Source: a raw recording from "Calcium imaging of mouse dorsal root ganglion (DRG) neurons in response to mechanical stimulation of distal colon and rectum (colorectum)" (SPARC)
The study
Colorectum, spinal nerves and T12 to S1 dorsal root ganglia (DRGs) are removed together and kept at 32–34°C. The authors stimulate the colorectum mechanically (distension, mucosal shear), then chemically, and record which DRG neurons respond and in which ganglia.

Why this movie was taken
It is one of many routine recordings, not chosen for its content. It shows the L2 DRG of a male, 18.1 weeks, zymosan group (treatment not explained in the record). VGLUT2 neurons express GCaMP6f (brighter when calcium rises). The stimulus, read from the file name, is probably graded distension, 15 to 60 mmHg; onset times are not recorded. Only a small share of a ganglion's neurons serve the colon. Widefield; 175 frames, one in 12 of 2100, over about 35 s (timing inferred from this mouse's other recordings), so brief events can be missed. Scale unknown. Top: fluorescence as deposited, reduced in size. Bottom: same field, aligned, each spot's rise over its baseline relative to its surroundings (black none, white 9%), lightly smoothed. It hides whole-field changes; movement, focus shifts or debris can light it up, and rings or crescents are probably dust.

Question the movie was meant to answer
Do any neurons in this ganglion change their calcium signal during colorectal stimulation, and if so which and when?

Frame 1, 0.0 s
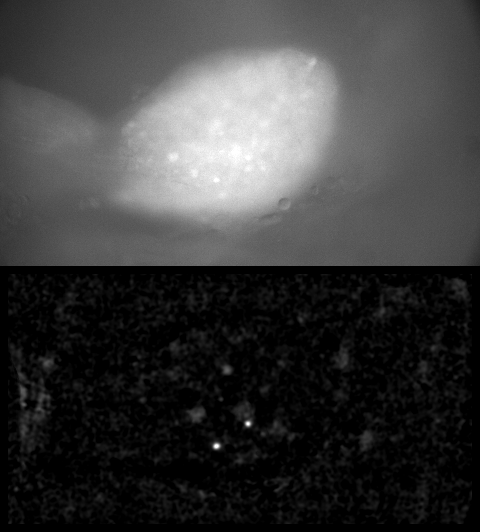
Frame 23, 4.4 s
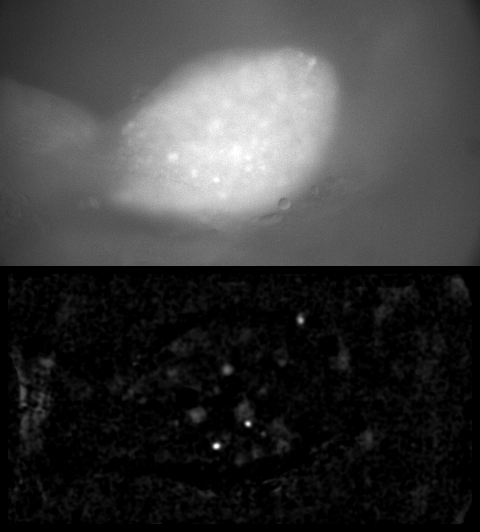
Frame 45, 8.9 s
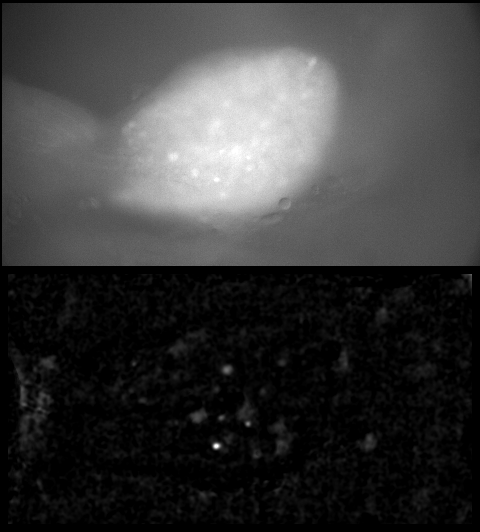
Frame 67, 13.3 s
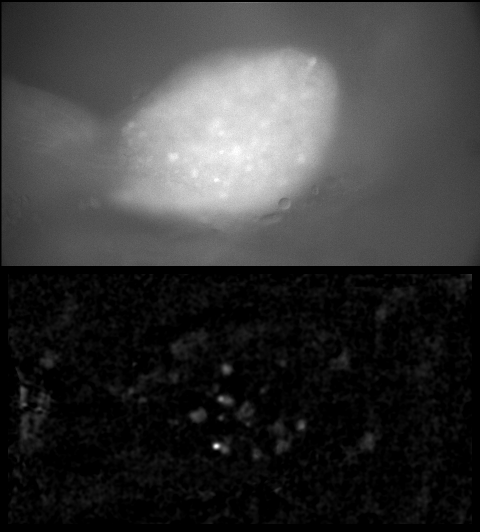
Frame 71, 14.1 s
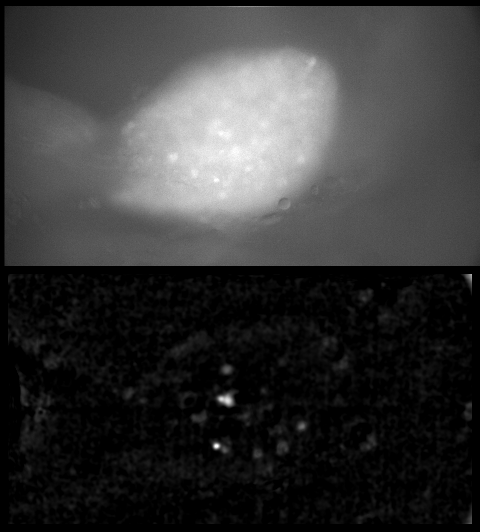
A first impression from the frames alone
One neuron shows a brief burst, then a plateau of nearly 10 s that starts at an inferred pressure release. Seen: the soma peaks near 1.2 s, halves in about a second and is silent from about 6 s. It reappears at 17.3 s as the ganglion slides back, is strong by 17.7 s, stays high through the next slide and its return, and falls after about 27 s. Inference: its own fast first decay makes slow clearance a poor explanation, so it probably switched to sustained firing. The start at a release, with no stop at the next release, suggests an off-response with afterdischarge, or a spontaneous bout that coincided with the release. Zymosan-related hyperexcitability is possible but untested.

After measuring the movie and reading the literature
A sensory neuron's long bout, probably spontaneous
One small nerve cell in a mouse ganglion lights up briefly and later stays bright for over ten seconds, starting just as a gut-stretching step seems to end, but the timing did not recur and other cells showed similar long bouts without stretching, so a spontaneous bout is the likeliest reading.

What could not be tested comes first: there is no pressure log, full-rate file, repeated single release or unstimulated recording, so the cause of this event stays open. What is seen is one plateau in one neuron.

The neuron is active when recording starts, peaks at about 1.4 s and returns to rest by 6-7 s through two bumps, slower and less regular than the first reader described. After ten silent seconds it rises within a second from 17.1 s and stays bright to about 28 s. Movement does not explain this: at nearly the same displacement before and after, the cell differs by 9.5 percentage points against a control spread of 0.4, at a fixed position. The soma is clipped through most of the plateau, so its length is measured but not its flatness. Single transients here last about 1.3 s, so continued firing or calcium entry is likely, though inferred.

Tissue displacement in three recordings fits the published 5-s pressure steps, placing the onset at the end of the second step. That link did not repeat. In two further distension recordings the neuron starts at no release; in one it rises over a second after the last, and in the other its trace is noisy, so that negative is weak. Pooling cells over three distension recordings, 1 of 32 bout onsets fell within 0.3 s of a release, this neuron's own, where chance predicts 1.8 (p = 0.84). The onsets are not fully independent, and the test cannot exclude one rare cell type.

Long bouts also occur without distension. Four spots in three of five recordings of this ganglion were on from the start for 10.9-20.5 s, one of them (13.5 s) almost wholly before any movement or flow jitter. A bump followed by a long plateau appears in one other cell in each of two shear recordings, one starting before visible flow jitter, one within it.

Against this reading: the onset matches the release to about 0.2 s, which a random onset would do to within 0.3 s only 7% of the time, and in another distension recording a different cell begins a 9.5 s bout close to the same release, though slightly early and already raised. The larger release at 23.6 s says nothing, since the neuron was already on.

I conclude that a spontaneous bout coinciding with a release is likeliest (about 60%), with an off-response (17%), delayed response (10%) or direct tug (10%) remaining possible. Spontaneous DRG activity under calcium imaging is known in inflammatory pain (PMC11017743); only this time course, in one example, is added. Any role of zymosan is untested. The source papers, as far as read, do not describe this pattern.

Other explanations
1. Off-response with afterdischarge, about 17%. For: 0.2 s agreement with the slide-back; step times fit the published 5-s steps; the partial parallel in Lyr1_3d cell (284,178). Against: B does not repeat it in two other distension movies; 1 of 32 pooled onsets near a release; similar bouts without distension.

2. Delayed response to the second step or wall rebound, about 10%. For: follows about 3.5 s of loading. Against: B flat during loading; not evoked by loading in the other trials.

3. Direct tug on nerve or ganglion at snap-back, about 10%. For: onset during fast movement. Against: snap-backs in the other movies start nothing in B. The larger snap-back here at 23.6 s is uninformative because B was already on. Not separable from 1 in one trial.

4. Motion, focus or neighbour artefact, under 3%. Against: displacement-matched test, fixed position, persistence.

5. Slow clearance rather than continued entry: unlikely over 10 s, since single transients last 1.31 s on average, but B's own falls are slow (half-times 2.4-3.0 s) and clipping could hide a decline at the top.

6. Zymosan hyperexcitability: cannot tell.

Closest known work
Nearest in kind: PMC11017743 (passages read): spontaneous DRG activity seen with GCaMP6s in vivo in inflammatory pain, blocked by lidocaine. Differs in ganglion (L4), skin inflammation, indicator, setting. What is left as new: only one example of a bump-then-plateau time course in an ex vivo L2 ganglion.

PMC7991386 (passages read): same laboratory and method; distension evokes summed transients; no release-timed or spontaneous plateau in passages read.

PMC6513768 (opened in part): same approach, lumbosacral ganglia; GCaMP6f returns to baseline in 1-2 s and sums above 0.5 Hz; no off-response in passages read.

PMC12140901 (passages read): vessel movement in nerve-injured DRG triggers clustered firing through Piezo2, mostly 5-20 s after pressing. Bears on the tug rival; needed nerve injury.

PMC4983075 (passages read): bladder afferent firing depends on pressure history; no off-onset plateau in passages read.

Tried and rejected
Refocusing or uncovering by the slide: rejected by displacement-matched frames and control sites. Two cells for early and late events: rejected, same position. Lyr1_3d early spot (0-3 s) as B: rejected, 3.3-4.3 px from the later spot while a landmark moved under 0.4 px. Flat plateau: not accepted because of clipping. General release-locking across cells: tested, 1 of 32 onsets, p = 0.84; the 32 include a few overlapping neighbour traces in Lyr1_3d and repeated bouts, so they are not fully independent. Re-measuring B with locally fitted offsets left the conclusions unchanged. Saline T13 movie as a distension control: weak, no visible displacement. Could the preparation of the movie create it? Keeping one frame in 12 limits onset timing to about 0.2 s and hides single transients; clipping can create a flat top; the lower panel's smoothing can shift onsets slightly; none creates the event, which is present in the upper panel. Widefield projection could blend overlapping cells. Searches for off-responses, afterdischarge and zymosan gave no direct match.

